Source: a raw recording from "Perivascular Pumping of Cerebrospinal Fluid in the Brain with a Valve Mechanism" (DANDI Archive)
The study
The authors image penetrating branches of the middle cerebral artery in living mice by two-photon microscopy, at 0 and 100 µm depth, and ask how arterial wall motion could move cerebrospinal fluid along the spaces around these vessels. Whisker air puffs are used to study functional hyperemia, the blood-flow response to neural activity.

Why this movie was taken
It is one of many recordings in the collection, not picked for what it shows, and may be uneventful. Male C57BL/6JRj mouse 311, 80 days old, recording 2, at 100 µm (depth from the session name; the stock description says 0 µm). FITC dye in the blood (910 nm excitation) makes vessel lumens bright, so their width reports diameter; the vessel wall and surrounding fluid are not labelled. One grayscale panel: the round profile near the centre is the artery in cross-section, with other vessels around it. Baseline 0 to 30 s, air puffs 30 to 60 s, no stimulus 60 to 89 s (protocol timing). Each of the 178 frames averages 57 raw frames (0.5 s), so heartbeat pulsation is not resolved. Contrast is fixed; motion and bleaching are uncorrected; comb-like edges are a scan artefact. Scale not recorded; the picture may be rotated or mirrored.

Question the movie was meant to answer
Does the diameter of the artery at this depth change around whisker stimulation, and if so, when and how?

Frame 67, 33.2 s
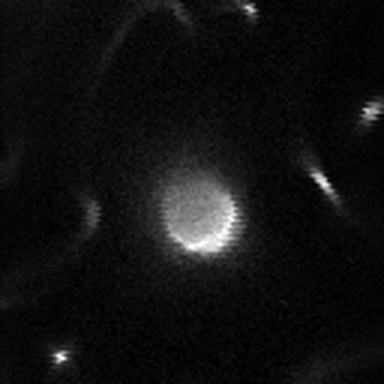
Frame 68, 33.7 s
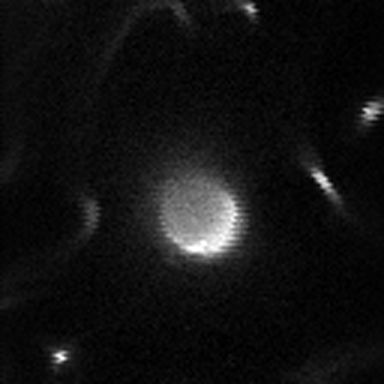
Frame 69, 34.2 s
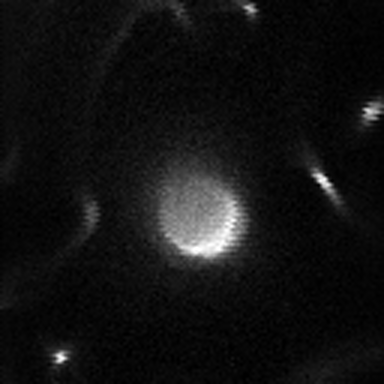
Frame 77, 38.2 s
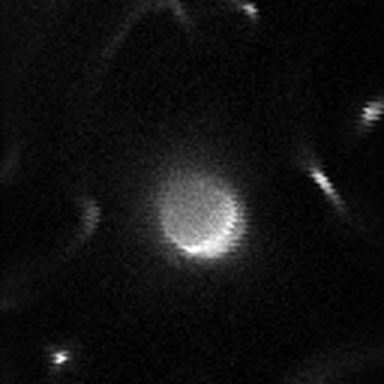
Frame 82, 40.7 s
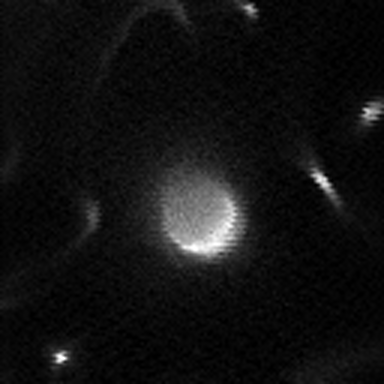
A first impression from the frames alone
Three roughly evenly spaced dilation surges occur only around the puff period, in an otherwise quiet vessel. Seen: the lumen widens abruptly from about 32.5, 44.3 and 57.8 s, so onsets are about 12 and 13.5 s apart. Calibre holds within about 1% from 5 to 32 s. After the third surge no fourth appears near 71 s, where the same spacing would put one. Known: arterioles can show spontaneous vasomotion near 0.1 Hz. Inference: the puffs may have pushed a quiet muscle ring into a slow oscillation that stopped when drive ended. Grouped puffs or bouts of arousal or movement are equally possible. Three events cannot establish a rhythm.

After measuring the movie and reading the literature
Whisker puffs give repeated, separate artery widenings
During 30 seconds of air puffs to the whiskers, a brain artery in this mouse widened three separate times, and four of the six recordings examined show two to four such widenings at differing spacings, but without records of puff times or behaviour the cause of the later ones cannot be told.

What caused the later widenings cannot be tested here, because the files carry no puff times and no behaviour. That they happened is clear.

An artery feeding the cortex usually widens when the whiskers are stimulated. In this recording it widened three times. Diameter held within about 0.5% (SD) from 5 to 30 s, then rose from 32.2, 43.8 and 57.3 s to +18%, +13% and +20%. The edge moved out in 8 of 8 sectors, unevenly. Half-rise intervals were 11.3 and 13.8 s, and no surge came near 71 s. Frame shift was below a pixel and thresholds agreed. Averaging to 0.5 s frames blurs onsets but should not create surges lasting many seconds. The artery stayed 4 to 5% wide between surges, and also widened 3.5% in the first 5 s, before any puff.

Two or more surges were detected in 4 of 6 recordings, from 2 of 4 mice. In 5 of 6 recordings the first rise came at the same time (half-rise 32.6 to 33.6 s). Then they diverged: two surges 16.2 s apart in the same mouse at 0 µm, four surges 8.7 to 10.5 s apart in mouse 313, and only a weak late rise in mouse 309. Mouse 305 did not respond during puffs but dilated near 83 s.

My best guess, at about 55%, is discrete responses to puff onset and then to renewed drive from grouped puffs, whisking, small movement or arousal. Three results count against it. Intervals in the main movie and mouse 313 are more even than random timing gives (combined P 0.002 with no dead time, 0.25 with 8 s). A later recording of the same field resembles the main timing (velocity correlation 0.87), although its middle rise is 1.6% and escaped the detector. And image misfit shows no movement at any of the three main onsets, with a control showing that shifts of 2 pixels for half a frame would be seen. Whisking and arousal need not move the image.

A puff-started oscillation or vessel-specific cycle is therefore possible, at about 20%, but not shown. Three surges cannot establish a rhythm.

The nearest paper I opened, PMC9780254, reports a two-part arteriole response to 30 s whisker puffs in awake mice, with running at onset and offset. What remains new is the single-trial description of several separate surges. The dataset's own paper (PMC10509587) could not be opened and may plot these traces. Puff timestamps, behaviour video and repeated trials per vessel would decide the cause.

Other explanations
1. Puffs start a slow oscillation or a vessel-specific dilation-recovery cycle that stops with drive (first reader's reading): about 20%. For: evenness of intervals in main and mouse 313 if dead time is short, and the repeat in rec_16006593. Against: the same mouse at 0 µm gives 2 surges 16.2 s apart; mouse 309 has no detected second surge; the repeat uses a 1.6% rise the detector missed; no ringing after puffs. With an 8 s dead time the evenness is unremarkable (combined P=0.25).
2. Bimodal sustained hyperaemia with a late component at 20 to 30 s (PMC9780254): about 15%, as the main account of the last surge. For: a late rise at half-rise 58.4 to 58.9 s in 3 of 6 recordings (main, 593, weakly 309). Against: it does not explain the 44 s surge or four surges in mouse 313; the published phase is progressive.
3. OFF response to the end of puffing: about 8%. Against for main: onset 57.3 s precedes the nominal end. Possible for mouse 313 (60.9 s). Protocol timing is nominal.
4. Motion, focus or threshold artefact: about 2%.
5. Fixed puff grouping common to all mice: unlikely, because later times differ across recordings. Grouping specific to one session is untested and is included in the best guess.

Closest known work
Nearest, PMC9780254 (opened): awake mice, penetrating arterioles, 30 s whisker puffs. Same: rapid peak within 5 s, then a second component during sustained stimulation; running at puff onset and offset. Differs: trial-averaged, two components and a progressive late phase. Left as new: single-trial traces with two to four separate surges in 4 of 6 recordings from 2 mice, a descriptive addition only.
- PMC8802326 (opened): fidgets and arousal drive much of spontaneous haemodynamics, including signals called vasomotion. Differs: a methods guide, not this pattern.
- PMC9010417 (opened): locomotion and whisker responses generally sum linearly. Differs: surface spectroscopy; the passages read concern 2 s stimuli.
- PMC11023696 (opened): 0.25 Hz visual stimulation entrains vasomotion, which stops when the stimulus stops. Differs: the drive is periodic and repeated training is needed; wide-field signal.
- PMC12096159 (opened): spontaneous vasomotion in pial arterioles. Differs: passages read do not concern stimulus-started oscillation.
- PMC12567072 (opened): valve simulation; no comparable traces in passages read.
- PMC10509587 and PMC10500159: tried, not available.

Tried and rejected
- Motion or focus artefact: rejected as the main cause on landmark shifts, threshold agreement and outward motion in 8 of 8 sectors. A small focus part is not excluded.
- Noise patch as a puff marker: similar patches occur at unrelated times (7 s in rec_16006593, 65 s in rec_16006588).
- My earlier view that the jitter measure was too insensitive to use: withdrawn after the positive control. It counts against large brief lateral brain motion at the main onsets.
- My earlier 75% for discrete triggered events: lowered to 55% after the interval test and that control.
- Mouse 309 matching main (velocity r=0.67, 0 of 60 shifts as good): this is a result for a shared late time, but it rests on one 2.3% rise.
- Circular-shift ranks are descriptive: neighbouring shifts are not independent and pairs were compared after looking.

